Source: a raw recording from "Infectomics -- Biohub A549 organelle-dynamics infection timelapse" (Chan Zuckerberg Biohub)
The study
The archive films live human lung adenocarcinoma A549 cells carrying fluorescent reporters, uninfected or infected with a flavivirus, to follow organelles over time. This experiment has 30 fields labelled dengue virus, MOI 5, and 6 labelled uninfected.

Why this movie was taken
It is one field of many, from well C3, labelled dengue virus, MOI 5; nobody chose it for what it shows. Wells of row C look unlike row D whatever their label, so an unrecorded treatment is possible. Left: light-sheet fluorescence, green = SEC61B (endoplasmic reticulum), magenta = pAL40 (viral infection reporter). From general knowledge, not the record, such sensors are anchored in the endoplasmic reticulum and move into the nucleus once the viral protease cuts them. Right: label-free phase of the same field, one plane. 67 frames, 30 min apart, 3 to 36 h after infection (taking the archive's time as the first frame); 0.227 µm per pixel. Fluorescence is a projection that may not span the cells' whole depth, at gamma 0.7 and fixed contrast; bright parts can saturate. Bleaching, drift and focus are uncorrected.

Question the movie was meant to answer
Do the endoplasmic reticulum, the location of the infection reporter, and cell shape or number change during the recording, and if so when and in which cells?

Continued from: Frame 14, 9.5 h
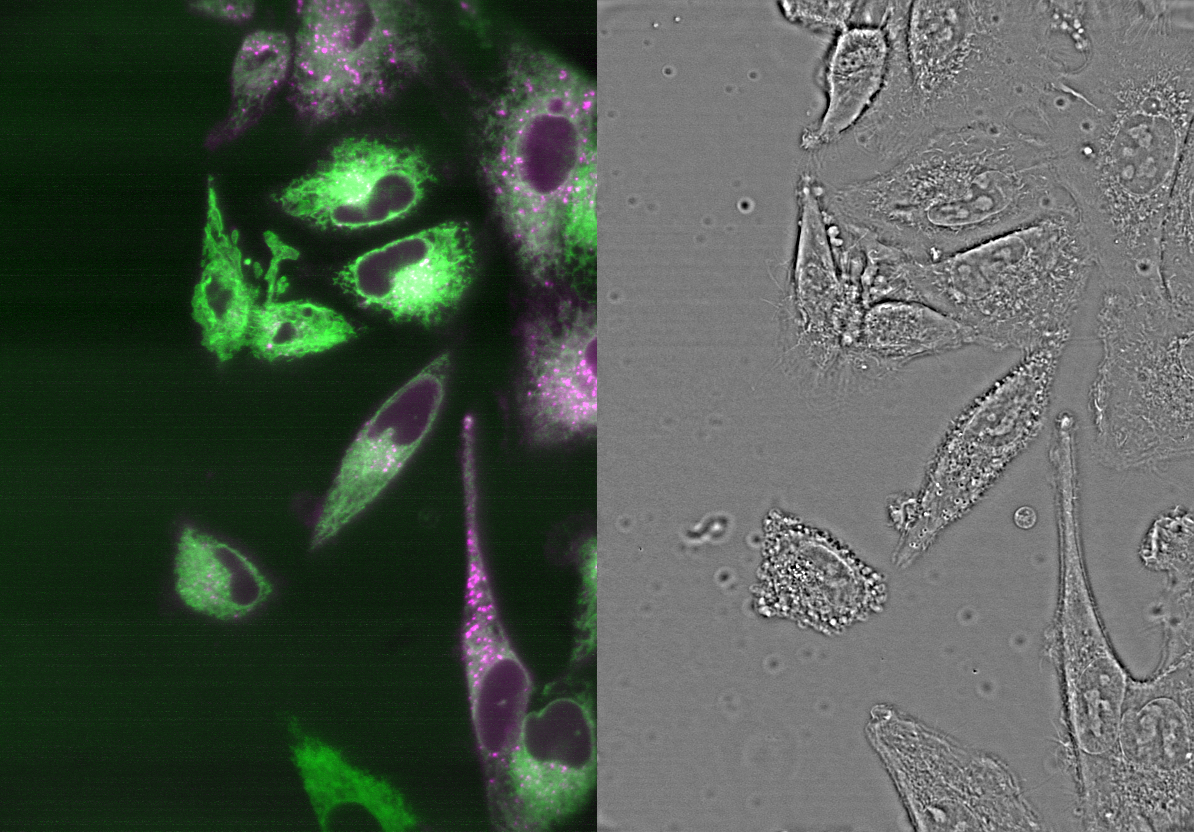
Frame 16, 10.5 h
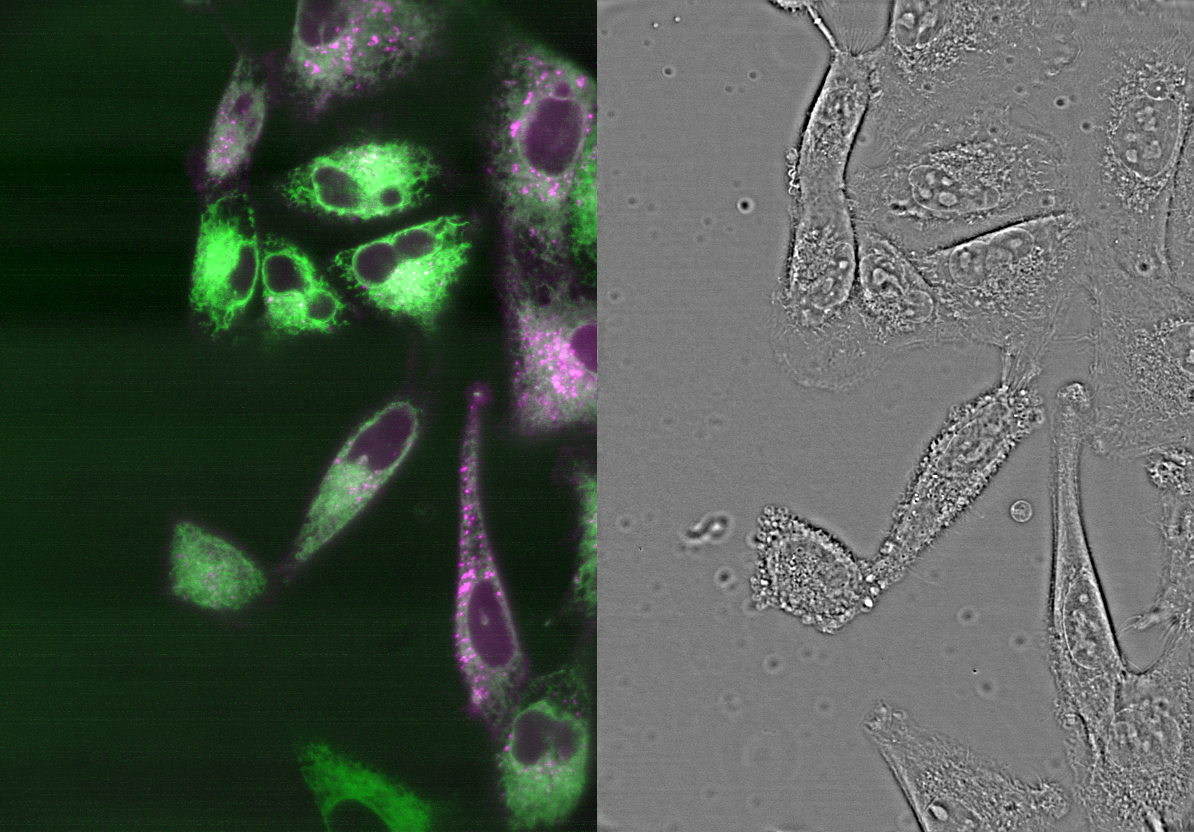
The newest SEC61B-rich daughters finish respreading and enter early interphase: by 10.0 h their blebs and the branched protrusion are gone and their nuclei have enlarged. The left daughter packs its ER on the side away from its sister, the same mirrored layout as before.

The compact cell at the upper margin very probably arose by division rather than retraction: by 10.0 h a thin bridge with a refractile bead, the appearance of a midbody, joins it to the cell at the field edge.

Nuclei in the SEC61B-rich family are becoming strongly lobed. In the right-hand new daughter and both older ones, notched nuclei become two rounded compartments outlined by SEC61B by 10.5 h, with dense ER beside the constriction. Centrosomal or cytoskeletal forces probably pinch them, but thin bridges could be hidden, so nuclear fragmentation is not established.

The spindle cell retracts its former front, leaving fibres, and its tail rejoins the knobbly cell by 10.0 h. That cell's nuclear shadow is lost by 10.5 h, perhaps under overlying ER. The long-process cell's nucleus and rear advance toward its tip, so it now translocates. No nucleus shows clear pAL40 release.

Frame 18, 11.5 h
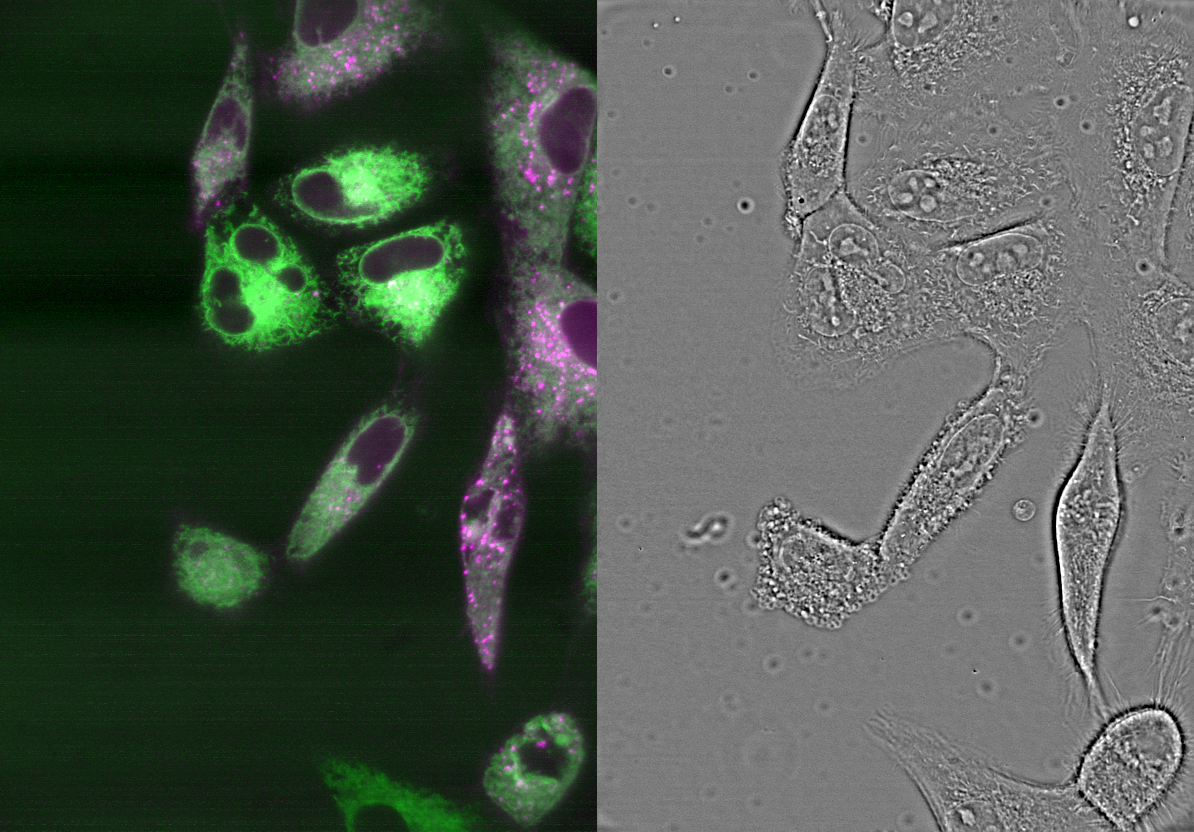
Cytokinesis may have failed in the newest SEC61B-rich daughters. The gap between them closes by 11.0 h, and by 11.5 h the two large nuclei and a small side compartment surround one shared mass of dense ER, with no border in phase. Regression of an unsevered bridge would produce a binucleate cell within this time, though tight overlap remains possible. In the right-hand older daughter, the two compartments become one elongated nucleus by 11.0 h, so that constriction was reversible folding, not fragmentation.

Between 11.0 and 11.5 h the cell below the long-process cell rounds up on retraction fibres. SEC61B surrounds an irregular clearing containing pAL40 puncta, as expected in mitosis. The long-process cell also retracts both ends into a spindle, and ER strands and puncta break up its nuclear area. It is probably entering mitosis too, but a crumpled nucleus is possible.

The knobbly cell's nuclear outline returns. No intact nucleus accumulates pAL40 above cytoplasm.

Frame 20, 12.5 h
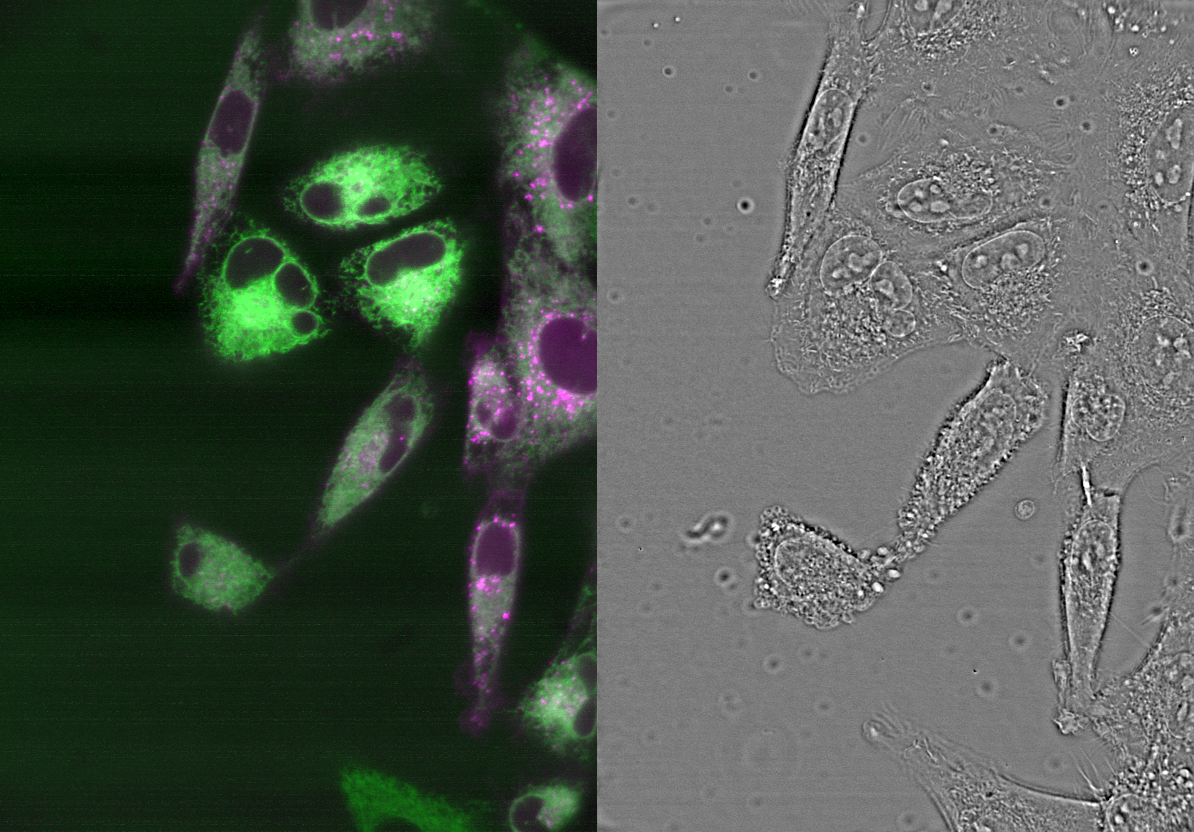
Both suspected mitoses finish, so the long-process cell's broken-up nuclear area at 11.5 h was mitotic rather than crumpled. By 12.0 h it is two compact daughters joined by a narrow bridge, the late stage of cytokinesis. By 12.5 h they respread along their mother's axis, with pAL40 puncta in both and a refractile rod between them, probably the midbody. The lower nucleus is a smooth oval; the upper appears as two compartments, either folded or unevenly reassembled. The rounded cell below also yields two daughters by 12.0 h, each with ER and a rebuilt nucleus.

The suspected binucleate cell keeps its nuclei together: they swing to one side by 12.5 h, opposite a single dense ER mass and within one continuous outline, which strengthens the case for failed cytokinesis. In the upper older daughter, a second nuclear compartment reappears, consistent with reversible folding.

The spindle cell's nucleus is squeezed and indented beside its ER. Some nuclei carry a diffuse pAL40 haze, including the lower new daughter's and that of a large cell at the margin, but not clearly above cytoplasm, so protease release remains unproven.

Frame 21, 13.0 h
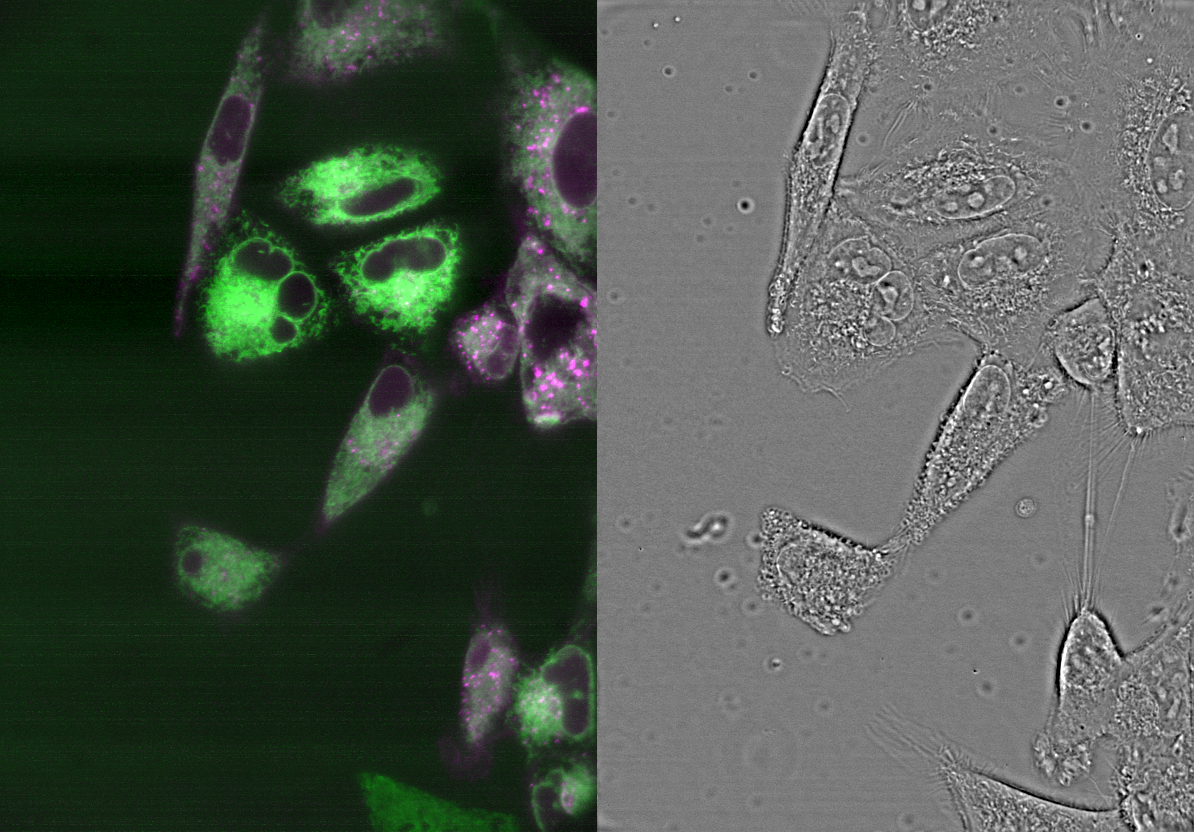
The two daughters of the long-process cell are crawling rapidly apart, stretching the connection between them into long, straight strands. A small bead midway along is probably the midbody, so abscission may be incomplete, although some strands could be retraction fibres. The upper daughter becomes compact and its nucleus keeps two compartments; the lower one moves away as a short, tapered cell.

The large cell beside the upper daughter is probably entering mitosis. Its spread edge withdraws, leaving retraction fibres, and its smooth nucleus gives way to an angular clearing bordered by SEC61B-marked ER, with pAL40 puncta gathered below. The clearing is darker than the former nucleus, so any soluble pAL40 there may have dispersed at envelope breakdown, but this is not evidence of protease release.

The spindle cell's squeezed nucleus becomes a smooth oval, and the upper older daughter's two compartments again become one elongated nucleus, while its sister's nucleus becomes more notched. This further supports reversible folding. The suspected binucleate cell keeps its separate nuclei around one ER mass.

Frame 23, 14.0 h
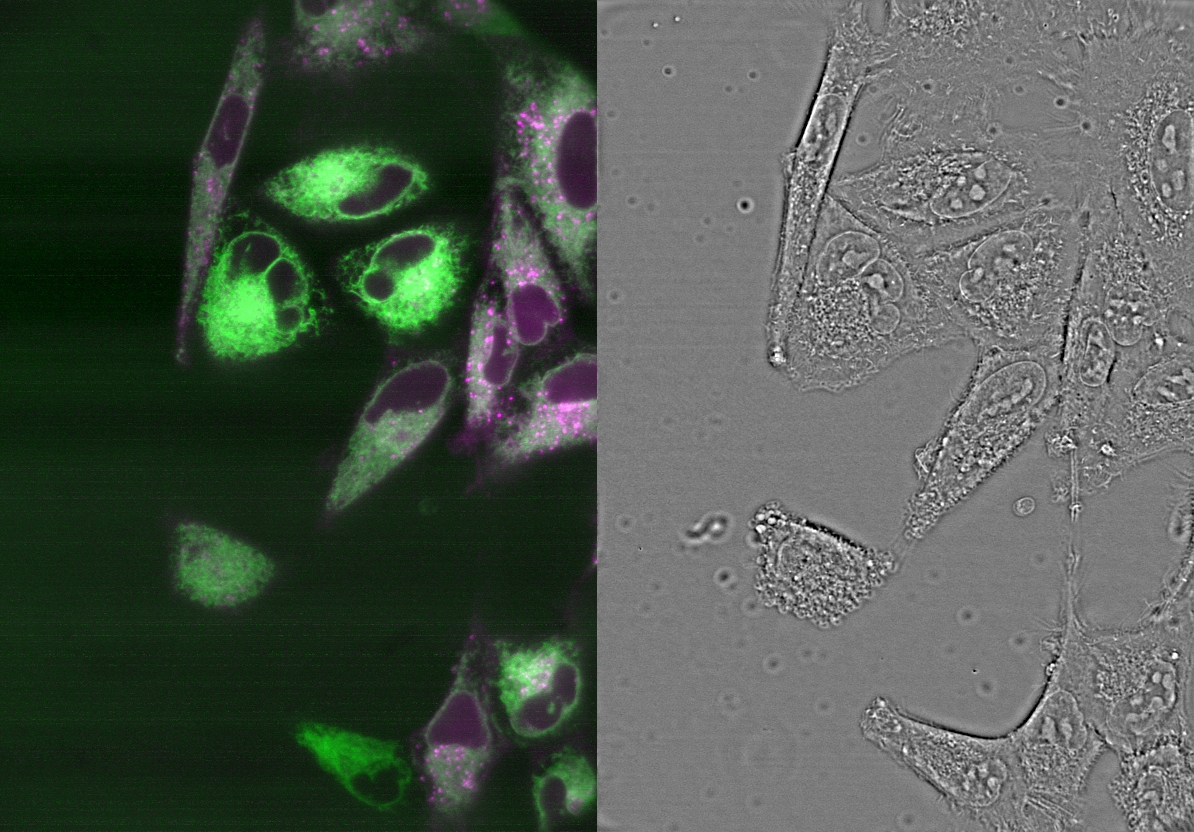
The large cell beside the long-process family completes mitosis, confirming the prediction from its dark, angular clearing. By 13.5 h two daughters lie there, both inheriting ER and pAL40 puncta, with ragged nuclear areas; by 14.0 h they have spread and rebuilt smooth envelopes, one nucleus heart-shaped. Their nuclei now carry an even pAL40 haze, clearer than in the SEC61B-rich cells, and the long-process cell's lower daughter shows a similar haze as its nucleus enlarges. Because this follows envelope reassembly, import of a small soluble, nuclear-targeted fraction is the likeliest source. Low protease activity is possible, but in the heart-shaped nucleus the haze reaches only about 0.85 of the surrounding cytoplasm; persistence or brightening would distinguish them.

A strand still joins the long-process daughters, suggesting delayed abscission, though it may be only a retraction fibre. The upper daughter elongates along it.

The right-hand older SEC61B-rich daughter again forms two nuclear compartments, while the suspected binucleate cell keeps its layout. The flat cell at the lower margin retracts its broad sheet into a tapered body, with its nucleus distinct by 14.0 h. It carries SEC61B but almost no pAL40, so it could not report protease release even if infected.

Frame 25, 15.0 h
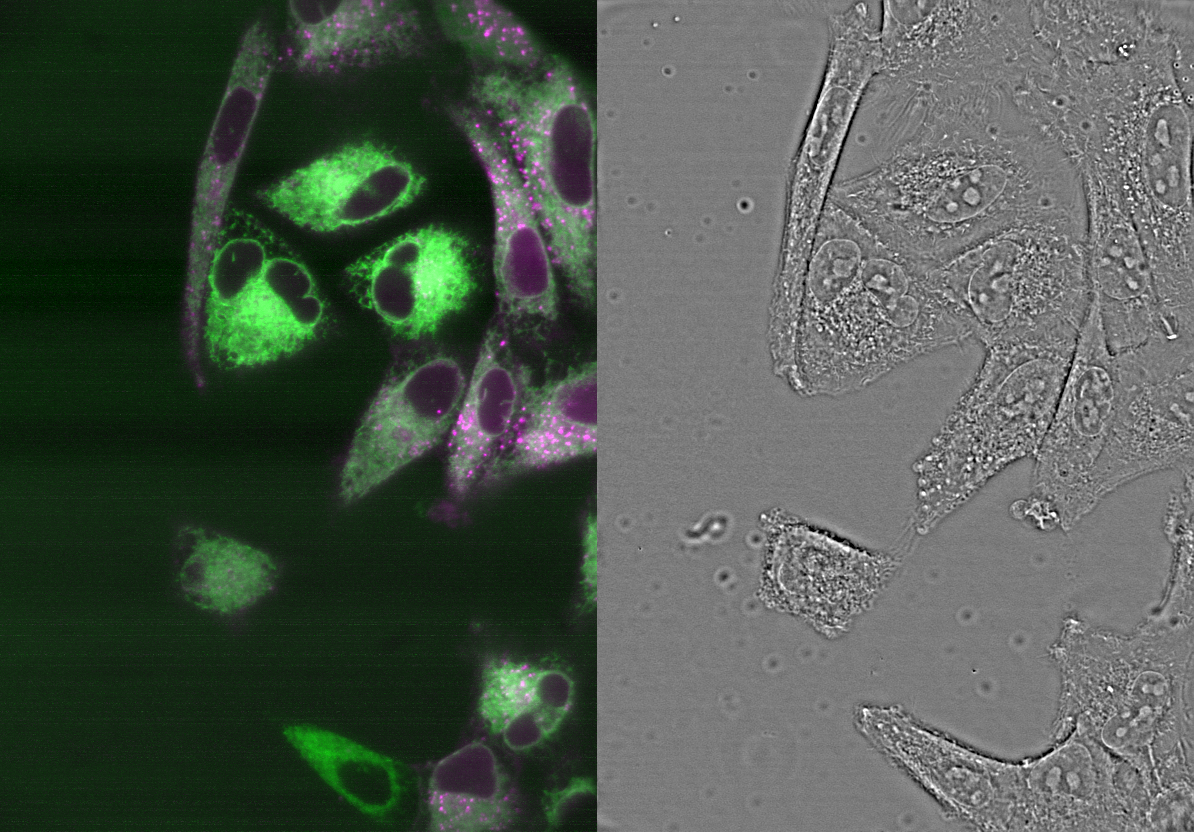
The long-process daughters have lost their connection: the strand spanning the gap is gone by 14.5 h, probably through abscission, though a retraction fibre could simply have snapped. The upper daughter keeps a knobbly, pAL40-positive tip where the strand had been attached, and the lower one withdraws its pointed apex. The upper daughter's nucleus becomes a single oval with SEC61B-marked folds running into it, so its earlier two compartments were probably folding rather than uneven reassembly.

Its neighbour smooths a heart-shaped nucleus into an oval and elongates, with puncta spreading along its process. Its nuclear pAL40 haze persists without clear brightening, favouring a stable soluble fraction over growing protease release.

The right-hand older SEC61B-rich daughter merges its compartments at 14.5 h and shows two again by 15.0 h. The suspected binucleate cell's side compartment now looks like a lobe of one nucleus. A cell beside the lower daughter also shows two compartments, weakening the idea of a tendency confined to one family.

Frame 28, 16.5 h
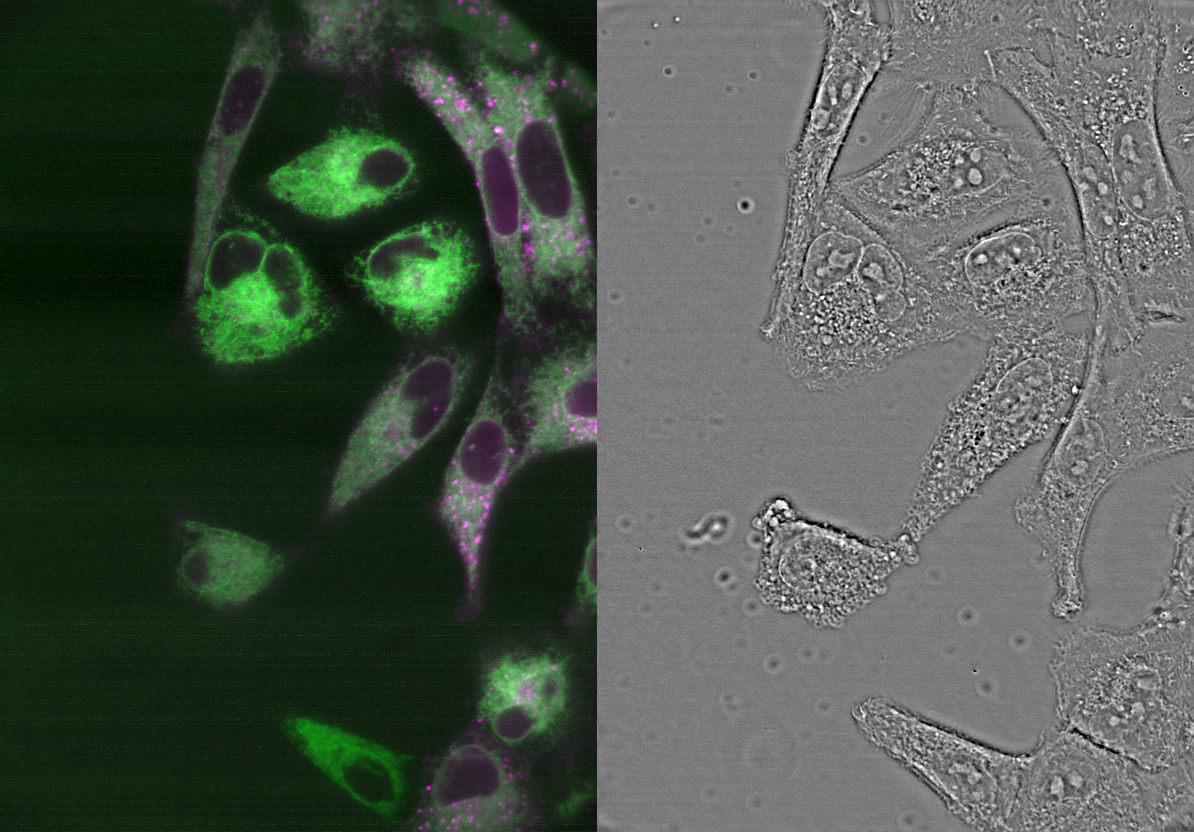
The cells keep migrating without detectable protease release. The strongest pAL40 nuclear haze, in the slender neighbour of the long-process family, fades as that nucleus narrows and moves away from the family, mostly after 15.5 h. Progressive cleavage should brighten it, so this favours a limited soluble fraction, although focus may contribute.

The long-process cell's upper daughter turns its knobbly tip into a thin leading process. pAL40 puncta enter the process while the nucleus follows, suggesting microtubule transport coupled to nuclear movement. The long, thin cell beside the SEC61B-rich group withdraws its tail by 16.5 h. The knobbly and spindle cells meet through their tips by 15.5 h and remain in contact.

In the right-hand older SEC61B-rich daughter, two nuclear compartments rejoin into one crescent as dense ER swings around them. The suspected binucleate cell's side lobe also largely merges into its neighbouring nucleus, while the two main nuclei press together. Both changes support reversible nuclear folding.

